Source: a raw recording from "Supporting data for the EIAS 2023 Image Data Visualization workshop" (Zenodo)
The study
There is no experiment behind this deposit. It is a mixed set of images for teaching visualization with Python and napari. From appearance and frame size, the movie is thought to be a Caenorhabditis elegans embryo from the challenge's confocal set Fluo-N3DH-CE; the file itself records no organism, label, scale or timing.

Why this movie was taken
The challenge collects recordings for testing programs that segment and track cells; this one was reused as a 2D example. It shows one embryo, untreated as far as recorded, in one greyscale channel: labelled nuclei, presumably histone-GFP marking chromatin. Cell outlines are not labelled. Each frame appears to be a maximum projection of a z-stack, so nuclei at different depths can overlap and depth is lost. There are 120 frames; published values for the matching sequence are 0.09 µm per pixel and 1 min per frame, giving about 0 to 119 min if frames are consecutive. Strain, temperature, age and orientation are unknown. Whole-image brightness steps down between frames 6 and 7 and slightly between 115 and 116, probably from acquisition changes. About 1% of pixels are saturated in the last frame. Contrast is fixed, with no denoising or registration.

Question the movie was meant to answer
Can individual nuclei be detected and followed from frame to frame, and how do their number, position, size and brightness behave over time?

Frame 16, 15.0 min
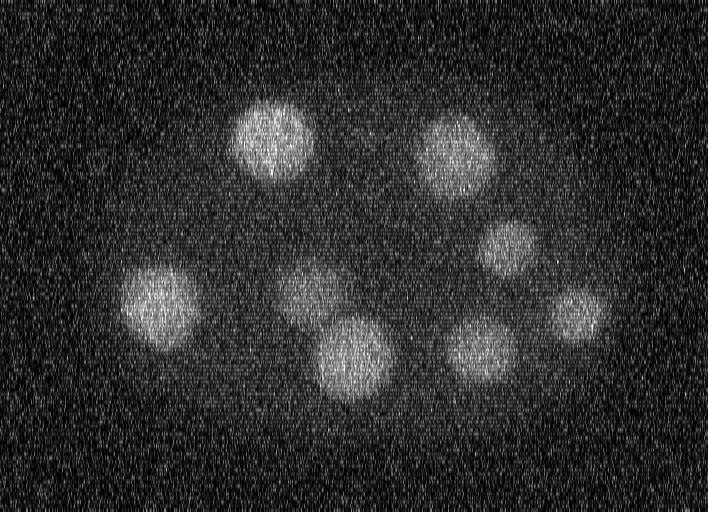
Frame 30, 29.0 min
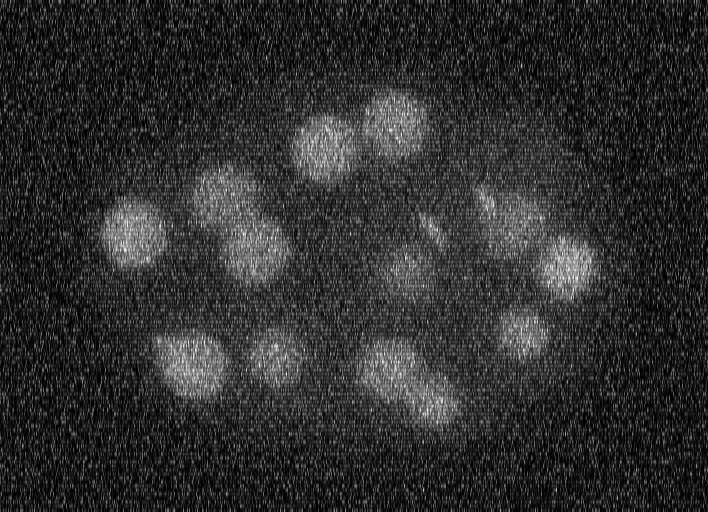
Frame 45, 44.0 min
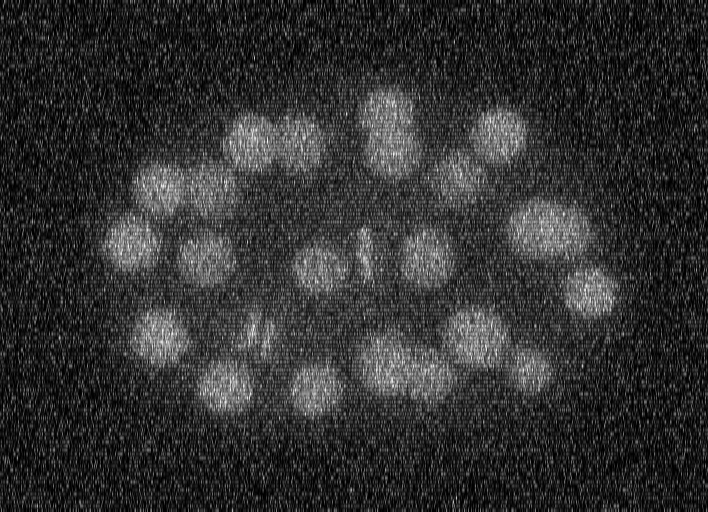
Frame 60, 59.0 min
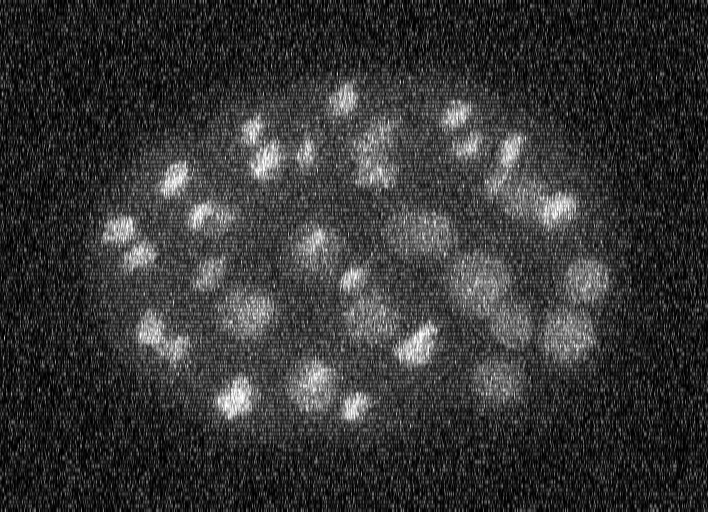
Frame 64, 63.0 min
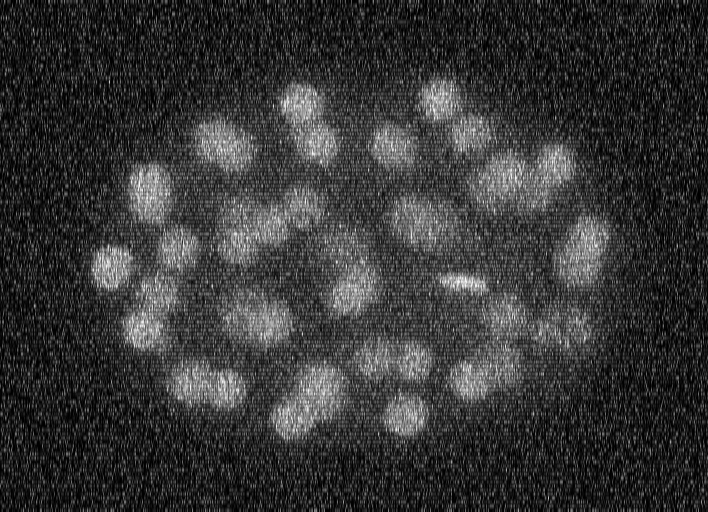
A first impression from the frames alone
Mitotic chromatin contrast reverses, from dimmer than interphase nuclei to much brighter. ABa and ABp are much dimmer than interphase nuclei at 3 min, and AB chromatin at 17-20 min is no brighter than neighbouring interphase nuclei. By 59 min condensed chromatin stands out, and at 85 and 119 min it is the brightest structure present. Within-frame comparison removes acquisition steps. One possibility is that a large soluble histone pool per genome fills early nuclei and escapes at envelope breakdown, while exponential growth of total DNA later shifts more label onto chromatin. That would make the soluble-to-bound ratio a readout of the DNA-to-cytoplasm ratio, possibly linked to the lengthening cycles. Face-on plates look dim, and the edge-on EMS and P2 plates at 6 and 10 min already look fairly bright, so orientation explains part of it.

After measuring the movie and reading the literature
Dividing chromosomes go from dim to bright
In one early embryo, chromosomes of the first dividing cells look dimmer than resting nuclei because much of the nuclear glow spills out at division, but in later divisions the sampled chromosomes are brighter than the nuclei they came from.

What could not be tested comes first: there is one embryo, one maximum projection, no 3D stack, no altered ploidy or histone dosage, and no record of the label. Cells were picked by hand and only partly matched for mitotic phase.

When a nucleus enters mitosis its envelope opens and anything not attached to DNA can escape. At the four-cell stage of this presumed C. elegans recording, two AB nuclei fade within one frame to faint chromatin while the cytoplasm brightens. Four rounds later, dividing chromosomes are among the brightest objects. The first reader's observation is real.

Compared with its own earlier nucleus, mitotic chromatin was brighter in 0 of 2 AB2 cells, 0 of 4 AB4, 5 of 7 AB8, 5 of 5 AB16 and 5 of 5 AB32. The switch comes at about 33-34 min, earlier than the reader placed it. Mean summed-signal ratio rises from 0.25 to 0.83; mean peak ratio dips in the last, saturated round. All twelve non-dividing nuclei stayed near 1, and cytoplasmic steps at AB mitoses (6-10) exceed all 37 placebo steps (maximum 2.6). Phase matters: AB4 sums fall from 0.52-0.70 to 0.27-0.35 within two frames.

Over AB2-AB8, mitotic label per cell is flat while interphase label more than halves. Later, mitotic label rises and interphase label stops falling, so constancy does not hold throughout. The projection alone is an unlikely cause: simulated with a fixed bound fraction it gives the opposite trend, whereas a fixed bound amount reproduces the sums through AB16 but not the peaks.

The inferred account is a large non-chromatin histone pool in big early nuclei that shrinks with nuclear volume. Against it, cytoplasmic steps do not shrink, and the mass balance exceeds its physical limit in four rounds, so it is only an order-of-magnitude check. The reader's titration idea is untested; estimated total nuclear label grows and the cytoplasm does not darken, which argues against a drained fixed pool. No link to cycle length was examined.

The source passages read do not mention this. Drosophila work already shows a free histone pool declining relative to mitotic chromatin over cleavage cycles, and C. elegans HIS-72::GFP is nucleoplasmic as well as chromosomal in oocytes and pronuclei. What remains is the round-by-round comparison in one worm embryo: a new case of a known kind. The decisive test is to integrate bound and released label in unsaturated stacks with altered ploidy or nuclear size.

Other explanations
1. Orientation, condensation or phase alone: explains scatter (AB8 0.85-1.40) and AB4's phase-dependent sums, and may contribute to peaks. It does not explain 6 of 6 AB2/AB4 cells below 1 in all frames tested. Sole cause: 0.1.
2. New label (translation, or more than one transgene) adding to chromatin after about 55 min: overall brightness and mitotic sums rise then. The switch at 33-35 min comes first. Contributor to later rounds 0.6; sole cause 0.05.
3. Fixed soluble pool drained by growing DNA: right direction, but total nuclear label grows and cytoplasm does not darken. Main cause 0.1.
4. Projection artefact: simulation with a fixed bound fraction gives the opposite trend at each tilt tested. Sole cause below 0.05; it does prevent absolute fractions.
5. Bleaching, gain or saturation: 12 of 12 controls near 1; saturation only lowers late peaks. Below 0.03.
6. Selection and crowding: hand-picked, conspicuous late plates and overlapping nuclei may inflate AB16/AB32; AB2-AB8 less affected.

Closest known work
Nearest: PMC12678481 (passages read). Drosophila H3/H3.3-Dendra2: free nuclear H3 falls over NC10-13, mitotic chromatin H3 falls and H3.3 rises, linked to N/C ratio. Same: declining free pool versus mitotic chromatin across cleavages. Differs: fly syncytium, defined endogenous-type tags, perturbations. Left as new: a same-cell mitotic/interphase comparison over five AB rounds in one presumed C. elegans embryo.
PMC1484599 (passages read): nearest in C. elegans; HIS-72::GFP fills the oocyte nucleoplasm, obscuring chromatin, and pronuclei show nucleoplasmic plus chromosomal label. It also reports metaphase bars with high fluorescence. No round-by-round series in the passages read.
PMC10058107 (passages read): cites Shindo and Amodeo 2019 (not opened) for soluble histones falling from 55% at NC11 to under 1% after the MBT in flies.
PMC10081851 (passages read): C. elegans H3 and H3.3 per nucleus by stage; no mitotic/interphase comparison in the passages read.
PMC8482033 (opened): HIS-72 signal reduced on meiotic chromatin.
PMC1501046 (passages read): same type of recording, lineage tracing only.

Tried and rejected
Automatic threshold segmentation merged nuclei and noise and was dropped for hand-placed, recentred apertures. Whole-embryo percentiles show cytoplasmic pulses but are contaminated by crowding. Cytoplasmic mass balance exceeds the physical maximum in four of five rounds. Constant mitotic label over all rounds was tested and rejected (rho 0.52, p=0.01); it holds only for AB2-AB8. The first pass counted two frames per AB2 cell (0.53); the per-cell value is 0.49. Ten searches found no direct C. elegans report; PMC2553703 (id from memory) is not in the open collection, so the strain was not verified.

